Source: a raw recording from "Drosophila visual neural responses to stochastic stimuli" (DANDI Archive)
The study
The authors alter ion channel expression in single cell types of the fly's motion-detection circuit to ask how the timing of excitatory and inhibitory inputs sets the speed tuning of the direction-selective T4 (light edges) and T5 (dark edges) neurons.

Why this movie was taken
It is one of many recordings in the collection, from a female fly labelled T4T5_GC6f_Slo, by its label a genetic control carrying the slo (slowpoke potassium channel) overexpression transgene with no target cell type. T4 and T5 in the optic lobe of the living fly express GCaMP6f, brighter when calcium rises, imaged by two-photon at 930 nm. Left: fluorescence, fixed contrast. Right: dF/F against each pixel's 25th percentile in this clip, from -45.1% (black) to +493.4% (white), dim pixels damped. The clip covers 0 to 59.69 s in 195 frames, each averaging 4 raw frames (about 0.31 s), taking the stated 13 Hz as correct; it is only the first 780 of 12762 raw frames. Visual stimuli were used in the session, but what was shown during this clip is not stored. Stripes or uniform flicker are probably stray stimulus light. Stored frames appear already motion-corrected, so black margins and jumps can occur. Scale is not recorded; orientation may be rotated or mirrored.

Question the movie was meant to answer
Does calcium in T4 and T5 neurons of this control fly change during the session, and if so where and when?

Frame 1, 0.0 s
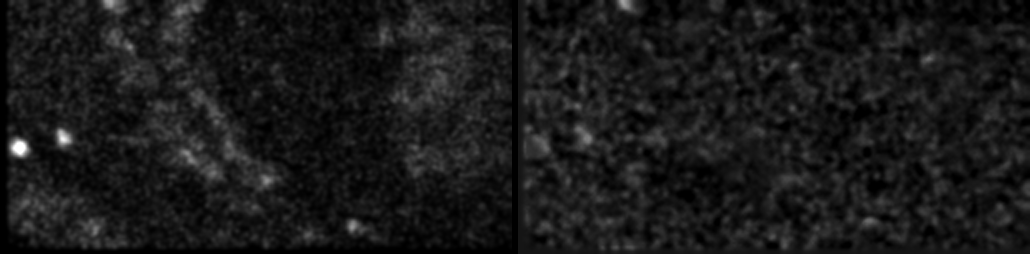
T4 and T5 are the fly's first direction-selective neurons. T4 dendrites in the medulla compute the motion of light edges and T5 dendrites in the lobula that of dark edges. Both send axons to the lobula plate, where four layers each carry one preferred direction. Each dendrite compares excitatory and inhibitory inputs from neighbouring points in visual space, so the relative timing of those inputs sets the speed the cell prefers. The study shifts that timing by changing channels such as Slowpoke, a calcium-activated potassium channel that helps repolarise neurons. This fly appears to carry the slo transgene without a driver for a target cell type, so its circuit should behave as unmodified.

At the start, GCaMP6f reports low calcium across most of the labelled population. The slanting, strand-like band and the fainter, diffuse region across a dark gap are probably separate T4/T5 neuropil layers, though the frame alone cannot identify them. A few compact spots, two especially bright, could be cell bodies, neurites or large terminals; their brightness may reflect high expression as much as high calcium. The dF/F is near baseline and grainy nearly everywhere, with only slight elevation at a few of these spots, so no coordinated response is evident yet.

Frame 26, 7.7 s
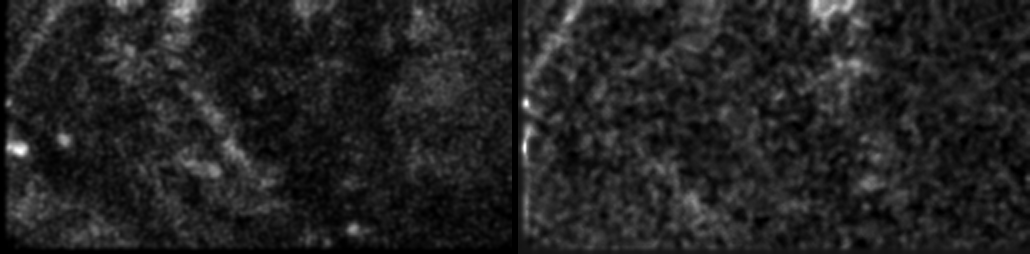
T4 and T5 open the clip with a short local burst, rest, and then become active in a different place. At 0.3 s a thin, neurite-like process beside the band brightens together with one spot on the strand facing the gap. By 0.6 s a tight cluster at the lower end of the other strand has risen about 2.6-fold in fluorescence; it stays high at 0.9 s and fades by about 1.8 s. As it fades, the top of the strand facing the gap brightens at 1.5 to 1.8 s, and small, weak patches appear across the gap at 2.2 s. Near 3.7 s the strand facing the gap brightens weakly along its length. Brief rises passing between sites suit separate terminals driven in turn, and if the strands are neighbouring lobula plate layers, differently tuned T4/T5 groups may have taken part. The stimulus is unknown.

After quiet to 7.1 s, a bent process running from the lower band to the lower margin lights up at 7.4 s with a single spot in the dark gap. By 7.7 s it is fading, while a second thin process in one corner and patches high in the gap have brightened. The diffuse neuropil and the compact spots stay in place, and the texture of that neuropil is unchanged, so calcium in normally dim neurites is likelier than new tissue coming into focus. High dF/F there is still inflated by the dark baseline. A faint, uniform background glow also begins to rise at about 7.4 s; it is probably stray stimulus light, so the screen may have started to brighten.

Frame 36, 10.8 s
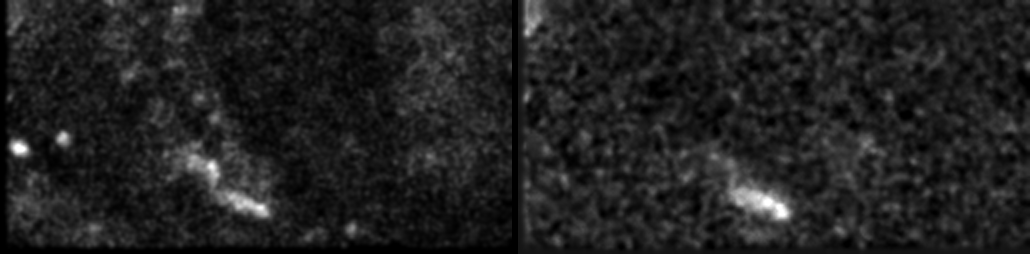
T4/T5 neurites at the lower end of the slanting band now show the band's strongest dF/F so far. A short segment brightens at 10.2 to 10.5 s, and by 10.8 s an adjoining, elongated stretch further down the band is strongly bright in both fluorescence and dF/F, about three times its resting fluorescence. The first segment shows less dF/F, partly because its baseline was already higher. The two compact spots hold their shape and brightness from 10.2 to 10.8 s, and the rest of the band stays dim, so a shift of the brain is an unlikely cause.

Other neurites lead up to this. At 8.0 to 8.3 s the lower end of the strand facing the gap brightens and fades, and the patches in the gap, strongest high up, fade by about 10 s. The corner process does not simply withdraw: its far part fades while the part nearest the corner keeps brightening until about 9.5 to 9.8 s, then declines. Neighbouring neuropil keeps its texture throughout, so successive calcium rises in different neurites fit better than tissue moving and settling back.

The lobula plate is retinotopic, so if this band is one of its layers, neighbouring terminals with a shared preferred direction were probably driven by motion in a small part of the visual field. Two sites are too few to show a direction of spread, and the stimulus is unknown.

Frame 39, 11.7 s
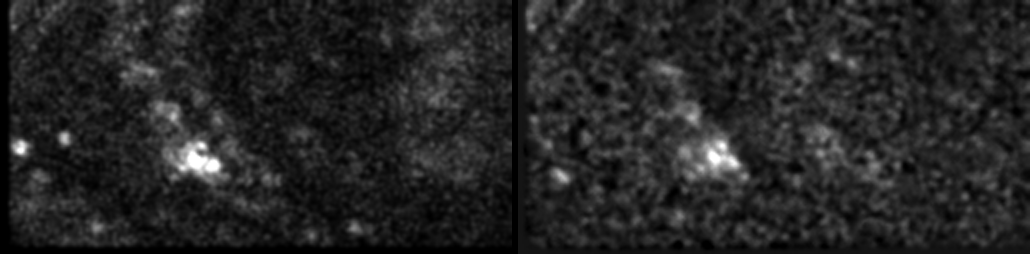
T4/T5 activity moves back up the band: the calcium rise leaves the lower stretch and builds in neighbouring neurites above it. At 11.1 s the lower stretch is already dimming while a spot just above it brightens. By 11.4 s the lower stretch has nearly faded, and at 11.7 s a tight cluster of compact spots, probably axon terminals, is strongly bright, with weaker rises further up. The fade within about 0.6 s fits GCaMP6f reporting a brief calcium influx that ends and is cleared.

The two bright spots stay in place, so sideways movement does not explain this. Patches across the gap also rise at 11.1 s and persist, in a changing pattern, at 11.7 s, so other neurites are weakly active at the same time.

The cluster had started to rise before the lower stretch, so activity reached the lowest point and then returned. Terminals sharing a preferred direction should not respond well to opposite motions. Local motion at successive places, or differently tuned groups, would fit better, but the stimulus is unknown.

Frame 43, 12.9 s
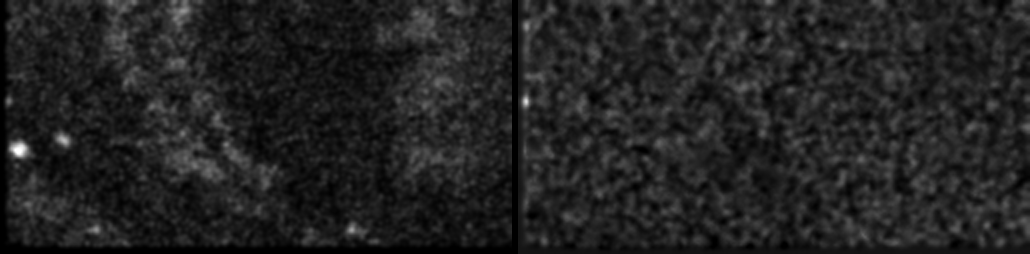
T4/T5 activity climbs one strand of the band in a last wave, then stops. At 12.0 s a compact spot well above the cluster becomes strongly bright while the cluster's dF/F begins to fall, and at 12.3 s a third spot brightens higher still. Such separate spots suggest individual terminals or small groups, probably driven in succession by something moving across neighbouring points in visual space. By 12.6 s only traces remain, and at 12.9 s dF/F is flat and both strands are faint, as expected if calcium influx stopped and calcium was cleared.

Short neurites across the gap, clearest at 12.0 to 12.3 s, fade along with the band, so the shutdown is shared by both places. A small depth shift could sharpen it, but the neighbouring neuropil keeps its texture and the two bright spots persist, so calcium falling in both groups is the simpler reading.

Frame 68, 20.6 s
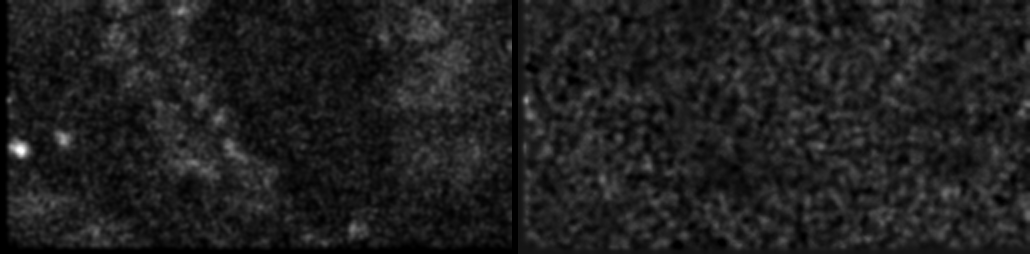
T4 and T5 stay at resting calcium from 12.9 to 20.6 s. The dF/F remains near-baseline grain along both strands and across the gap, and the small changes in strand texture are no larger than the flicker between frames. The strands remain faintly visible because GCaMP6f has some fluorescence at resting calcium.

In other recordings, T4 and T5 fire little without moving edges, because a static or uniform scene does not deliver the timed sequence of inputs they need. A still or blank screen, or motion outside the visual field of these terminals, would probably give this silence, but the stimulus is unknown.

The two compact spots hold both position and brightness, which suits high, steady expression better than fluctuating calcium. The tissue is also steady, and the neurites across the gap do not return. The earlier burst therefore stands out as a discrete episode, though its activity and movement components still cannot be fully separated.

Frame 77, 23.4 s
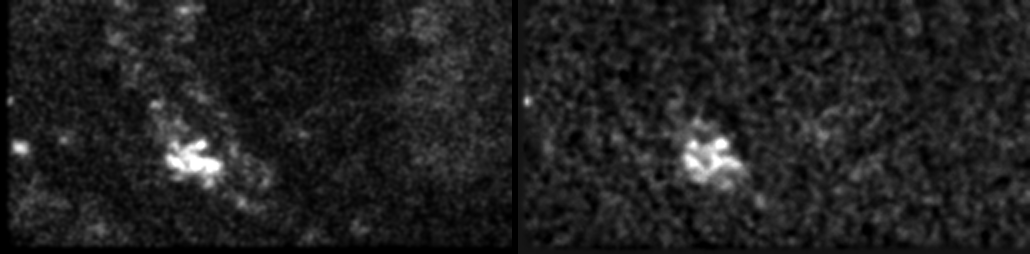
A compact group of T4/T5 neurites switches on after roughly ten seconds of quiet, broken only by a faint rise in the lower band and one small gap spot at 21.2 to 21.5 s. GCaMP6f in the band is still at baseline at 22.8 s. At 23.1 s the group is already strongly bright, together with a thin stretch below it at the band's lower end. By 23.4 s the lower stretch has largely faded while several adjoining lobes above it peak in both fluorescence and dF/F. The parallel strand and the rest of the band stay near rest. If the strands are lobula plate layers, the lobes are probably neighbouring terminals with similar tuning, driven by motion in one small part of the visual field. Their dendrites would depolarise when excitation arrives ahead of inhibition, opening voltage-gated calcium channels in the terminals.

The stretch below fading as the group peaks means activity is already moving up the strand, as it did from 10.8 s. A faint, uniform background glow, probably stray stimulus light, has been falling since about 20.5 s, so the screen may be darkening this time rather than brightening, which would favour T5. The stimulus is not recorded. The strand texture around the active group is preserved, so movement alone is unlikely to explain so strong and local a rise.

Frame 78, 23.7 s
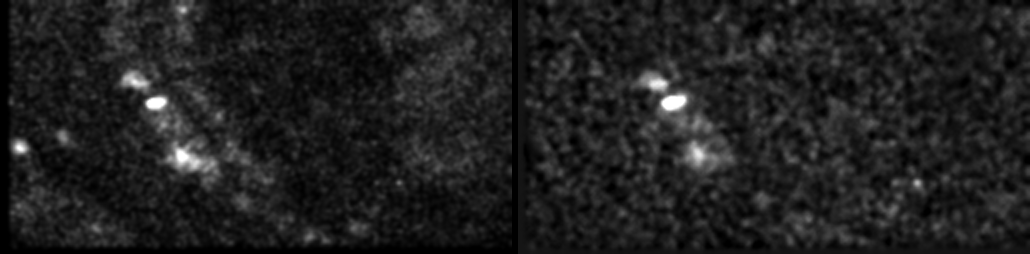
T4/T5 activity passes up the strand: calcium is already falling in the group that lit up at 23.4 s as two compact spots above it switch on. The nearer spot reaches the top of the dF/F scale and the farther one rises more moderately, while the lower lobes keep only a weak residue around one bright core. That fall within about 0.3 s fits a brief calcium influx followed by rapid clearance and GCaMP6f unbinding.

The new spots are separated from the old group, so calcium is probably not diffusing along one neurite. More likely, separate terminals were driven in turn as something moved across neighbouring points in visual space. The cluster-then-higher-spots order resembles the burst at 11.7 to 12.3 s, which hints at a repeated stimulus, though none is recorded.

The larger steady spot stays in place and the smaller one regains brightness, so slight refocusing may contribute but hardly explains such local rises.

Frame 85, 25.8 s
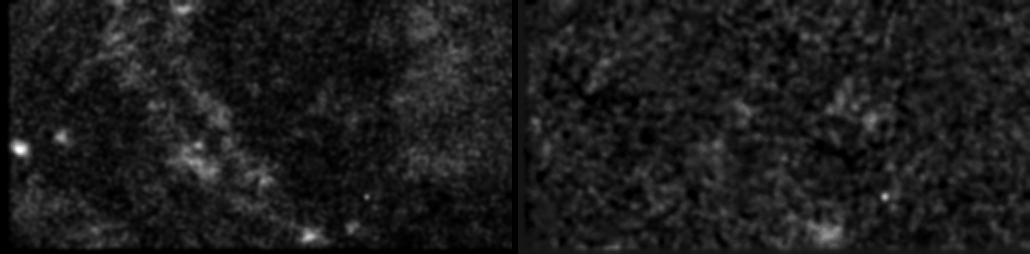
T4/T5 activity finishes its climb up the strand and then dies away. At 24.0 s the farther spot reaches strong dF/F while the nearer one is already shrinking. By 24.3 s both are weak, and only a faint rise appears higher up, lingering at 24.6 s. Each site is bright for only a frame or two, as expected if separate terminals receive brief calcium influx in turn and clear it quickly. The repeat of the earlier upward order strengthens the guess that a moving stimulus crosses neighbouring points in visual space, though none is recorded.

From 24.6 s activity appears elsewhere: a compact spot just beyond the lower end of the band rises to nearly three times its resting fluorescence, stays high for about 1.5 s and falls by 26 s, with weaker patches across the gap. A steady spot close beside it, near the lower margin, does not brighten with it, so a focus shift is unlikely to be the cause. This slower rise is probably prolonged calcium in one neurite or terminal, distinct from the brief ones in the strand.

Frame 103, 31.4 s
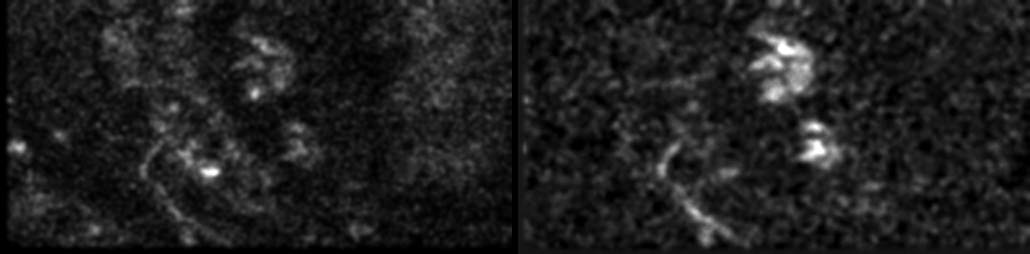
T4 and T5 rest until about 28.6 s, with flat dF/F and faint, steady strands. A thin, neurite-like process beside the band appears at 28.9 s, dims at 29.2 s, then strengthens to a peak near 30.2 s and is gone by 31.1 s. The strands and the two compact spots barely change meanwhile, and the process flickers rather than sharpening gradually, so calcium rising in a single axon fits better than a structure drifting into the focal plane.

At 31.1 s patches appear in the formerly dark gap, and by 31.4 s they have become two lobed groups, shaped like terminal or dendritic arbors. A differently placed, bent process now runs toward the lower margin, and one compact, terminal-like spot at the band's lower end is strongly bright. The bent process has the same path as at 7.4 s. Both compact spots beside the band dim in this one frame, but the neighbouring neuropil keeps its texture and position. These rises are therefore probably calcium in neurites that are nearly invisible at rest, although their high dF/F is inflated by the dark baseline. The faint background glow also begins to rise again at about 31 s, as it did at 7.4 s, so a brightening screen may be the shared cause; the stimulus is not recorded.

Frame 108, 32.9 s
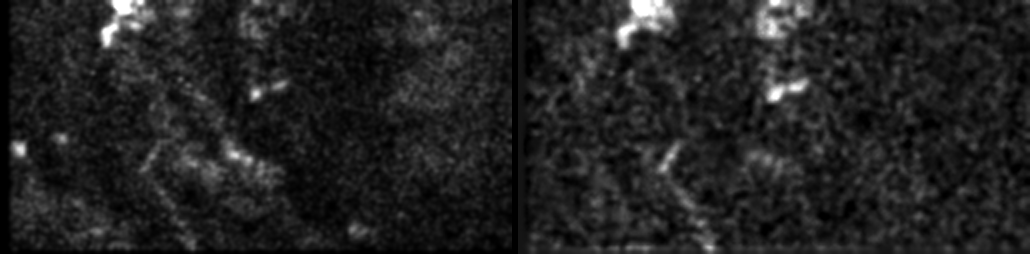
T4/T5 neurites on both sides of the gap are probably active in turn. The lower lobed group in the gap is already fading at 31.7 s while the upper group strengthens and extends farther up. From 32.0 s a cluster at the top of the band brightens, becoming intense in both fluorescence and dF/F by 32.9 s. By then the upper gap group has shrunk to a fading patch and two lower lobes. A single depth shift would not easily make neighbouring sites peak at different times, so this is a third burst, and it progresses upward at first.

The two lobes stay bright for over a second, longer than most terminals earlier, suggesting repeated or prolonged calcium influx, perhaps from sustained local motion; the stimulus is unknown.

The bent process peaks at about 32.0 s and fades together with the two lobes, keeping its path. That shared time course suggests the process and the gap arbors belong to the same cell or to cells driven together.

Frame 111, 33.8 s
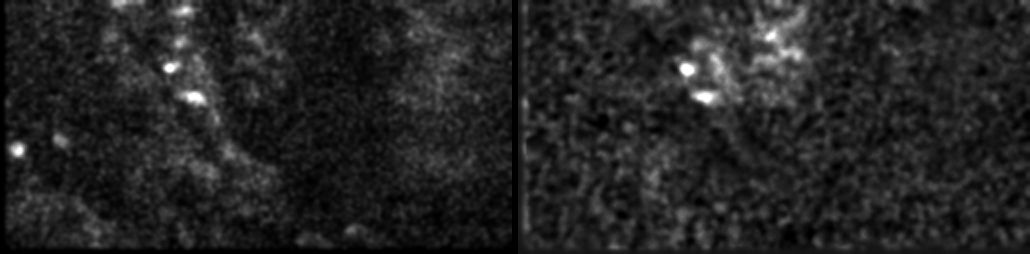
T4/T5 activity now runs down the band, opposite to the order in the earlier bursts. As calcium falls in the cluster at the top, a column of compact spots, probably axon terminals, lights up between that cluster and the gap by 33.5 s. By 33.8 s the upper spots have faded, the lowest of them has strengthened in place, and a new terminal-like spot is strongly bright below it, with a weaker rise along the strand beside them. The lower end of the same strand had brightened separately at 32.9 to 33.5 s and is back near rest by 33.8 s, so the order is not purely downward.

Adjacent lobula plate layers are known to prefer opposite directions, so motion reversal could recruit a second, oppositely tuned group. That is a guess, because neither layer identity nor stimulus is known.

Across the gap, the two lobes and the bent process fade together, while the upper group re-brightens until 33.5 s, then becomes diffuse. The steady spots hold position, and the staggered peaks favour real calcium changes.

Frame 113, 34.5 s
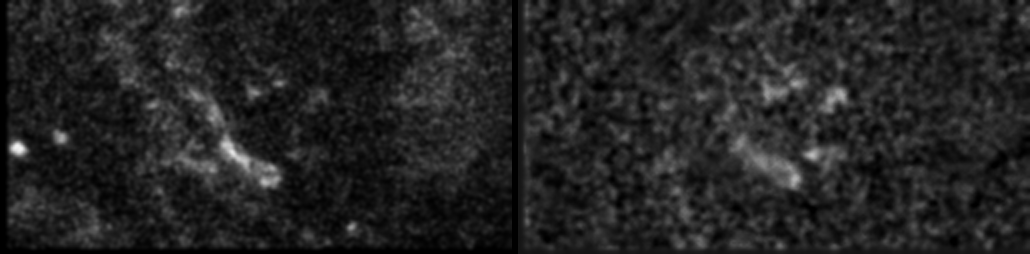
T4/T5 activity continues down the band, and neurites across the gap now follow the same downward order. By 34.2 s the lowest terminal-like spot is fading as calcium rises along the strand beside it. By 34.5 s the rise has left the upper strand and fills its lower end. The dF/F there is only moderate, partly because this stretch has a brighter baseline than the dark gap.

Across the gap, the two lobes at the lower edge of the upper group light up again at 34.2 s, and the bent process near the lower margin brightens with them in the same frame. The lobes then weaken as fainter patches appear beyond and below them. Matching progress on both sides would fit two retinotopic layers driven by one moving stimulus, though none is recorded.

A tilted layer drifting through focus could also mimic such a sweep, but the two steady spots barely move and the surrounding neuropil keeps its texture. The process and lobes rising and fading together a second time also fits calcium in linked neurites better than refocusing.

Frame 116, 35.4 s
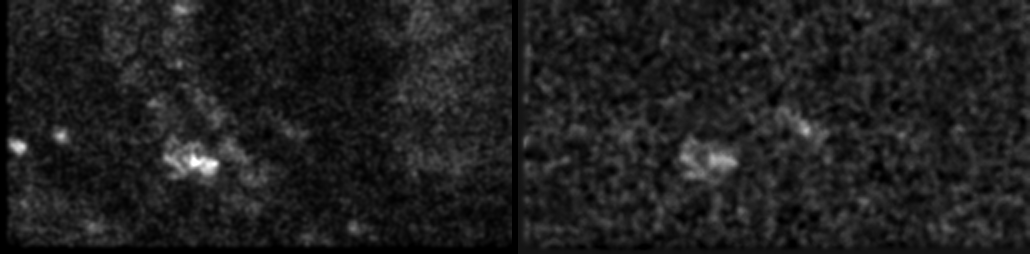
T4/T5 activity passes from one strand of the band to its parallel neighbour. In the strand that was bright at 34.5 s, calcium breaks up into a few weak dF/F patches by 34.8 s and is almost at baseline by 35.1 s. Meanwhile a single terminal-like spot on the other strand lights up for about two frames, and as it fades a tight cluster at that strand's lower end becomes strongly bright at 35.4 s.

If the strands are lobula plate layers, a second group with a different preferred direction has probably been recruited, as when local motion changes direction. The stimulus remains unknown, and one spot followed by one cluster is thin evidence for a downward sweep within this strand. Both strands stay recognisable and the two steady spots hold position, so calcium explains the handover better than movement.

Across the gap, the patches fade by 35.1 s, then a small one returns without moving farther down, which weakens the earlier idea of matched progress on both sides.

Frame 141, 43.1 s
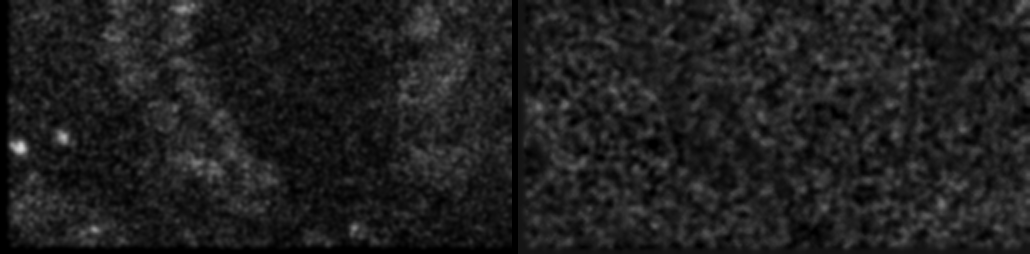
T4 and T5 fall back to rest and stay there. The strongly bright cluster at the lower end of the strand, and the small patch across the gap, have both lost their dF/F by 36.6 s, so calcium influx ended and calcium was cleared within about a second. From then to 43.1 s, dF/F is only grain. The cluster's site still looks slightly brighter than the strand around it, but without dF/F this is probably denser GCaMP6f-expressing neurites rather than lingering activity.

The handover between strands at 35.4 s therefore seems to have been the end of the third burst. Its abrupt stop suits neurons that follow their visual input rather than sustaining activity themselves, so local motion probably ceased, though the stimulus is unknown.

Both strands and the two steady spots hold position, and no thin processes appear. The faint background glow stays high and level, as it did during the rest from 13 to 20 s, so the screen was probably bright and still. In other recordings, T4 and T5 need moving edges rather than steady light, which would explain silence in a bright scene.

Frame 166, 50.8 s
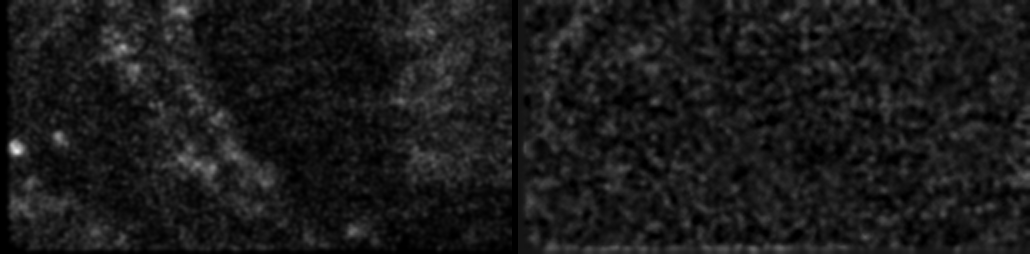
T4/T5 activity runs down the strand facing the gap, then returns to rest. After quiet at 44.3 s, the top of that strand brightens modestly at 45.5 s. Two spots midway down are strongly bright at 46.2 s, the lower strand follows at 46.5 s and its lowest part at 46.8 s. By 47.1 s the rise has reached a compact spot beyond the strand's lower end, near the lower margin, and a patch across the gap. The midway and lower sites reach more than 250% dF/F, and each fades within a frame or two, as expected for separate terminals receiving brief calcium influx in turn. The other strand stays near rest, so one differently tuned layer may have been driven alone; the stimulus is not recorded.

The spot near the lower margin then stays bright for about 2.5 s, as the same spot did at 24.6 to 25.8 s, and is near rest by 50.8 s, while the patch across the gap fades by 49.5 s. A steady spot beside it shows no matching rise, so prolonged calcium in one neurite is likelier than a structure passing through focus. The background glow falls slowly from about 44 to 50 s, as it did before and during the burst at 23 s, so both episodes may follow a darkening screen.

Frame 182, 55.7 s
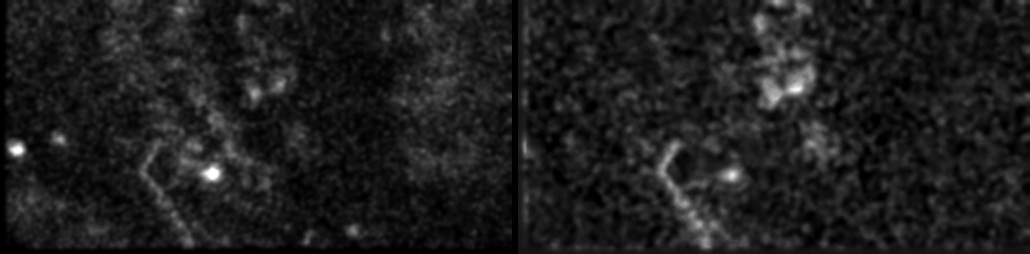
T4/T5 neurites rest until about 54.5 s, then several become active together. At 54.8 s a faint, thin process crosses beside the two steady spots. At 55.4 s one terminal-like spot at the band's lower end becomes intensely bright and faint patches appear in the gap. By 55.7 s the first process is gone, and a bent process runs from the lower band to the lower margin, probably an axon. A lobed, arbor-like group has lit up in the gap, with a weaker patch below it. The dF/F of the terminal-like spot is only moderate, partly because its baseline is higher.

The bent process and gap neurites were also active at 7.4 and 31.4 s, and the terminal-like spot at 31.4 s, so they recur about every 24 s. The background glow begins to rise at each of these times, which suggests that a brightening screen drives them, probably through light-edge-sensitive T4 cells, though no stimulus is recorded. Both steady spots hold position and brightness and the neighbouring neuropil keeps its texture, so calcium revealing normally dim neurites is the likelier explanation than refocusing.

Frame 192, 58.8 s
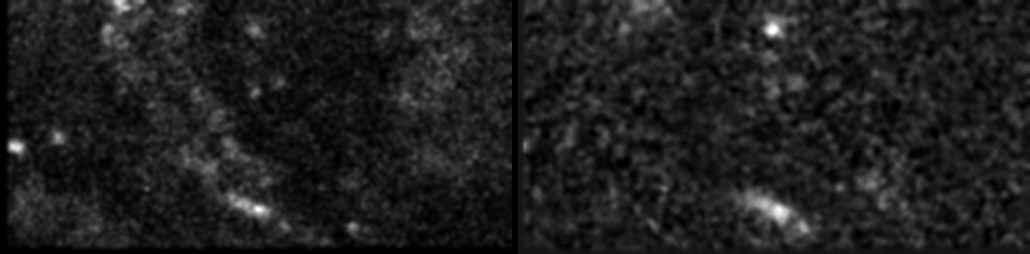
T4/T5 activity passes from the neurites in the gap to the top of the band, then to its lower end. The gap arbor and the bent process peak together at about 56.3 s. The arbor's two lower lobes then dim over roughly two seconds without changing place, while the process fades by 58.2 s. This slow decline suggests prolonged or repeated calcium influx, and fading in a fixed shape fits calcium better than refocusing. A cluster at the top of the band is intense from 57.2 to 58.2 s, while the lower end of the strand facing the gap brightens more weakly at 56.6 to 57.8 s. As the top cluster fades, an elongated stretch at the band's lower end becomes strongly bright at 58.8 s. One spot high in the gap group stays active.

Gap arbors first, then the top of the band with a weaker rise in the lower strand, closely repeats the sequence from 31.4 to 33.2 s. The bright lower stretch instead repeats the one at 10.8 s, 48 s earlier. A stimulus that repeats in part every 24 s, with some feature alternating, is therefore likely, though none is recorded.

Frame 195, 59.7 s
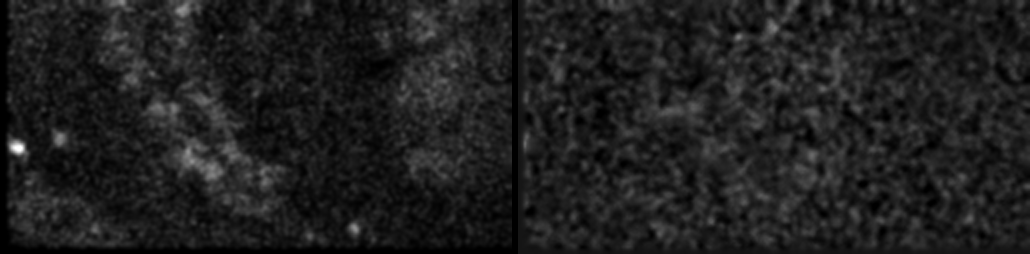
T4/T5 activity climbs the band from its lower end, then stops as the clip ends. By 59.1 s calcium has risen strongly in neurites just above the stretch that led at 58.8 s. By 59.4 s both sites are weaker and a moderate rise sits higher still, leaving only a faint trace further up at 59.7 s. Each site fades within about 0.3 to 0.6 s, as expected for separate terminals driven in turn. The two steady spots hold position, so sideways movement is unlikely, and a short process in the gap, visible only at 59.4 s, is probably a brief calcium rise.

The high gap spot also fades. The climb resembles the one starting at 10.8 s, 48 s earlier, but ends sooner. Part of the band has become active about every 12 s (near 11, 23, 35, 47 and 59 s), and the gap neurites joined strongly only in alternate episodes. Those alternate episodes fall while the background glow rises, and the episodes near 23 and 47 s fall while it declines. Light edges and dark edges alternating would explain this, with T4 dominating the first kind and T5 the second. The band order also changes, upward near 11, 23 and 59 s but mainly downward near 34 and 46 s, as if direction switched as well. No stimulus is recorded, so both are inferences.

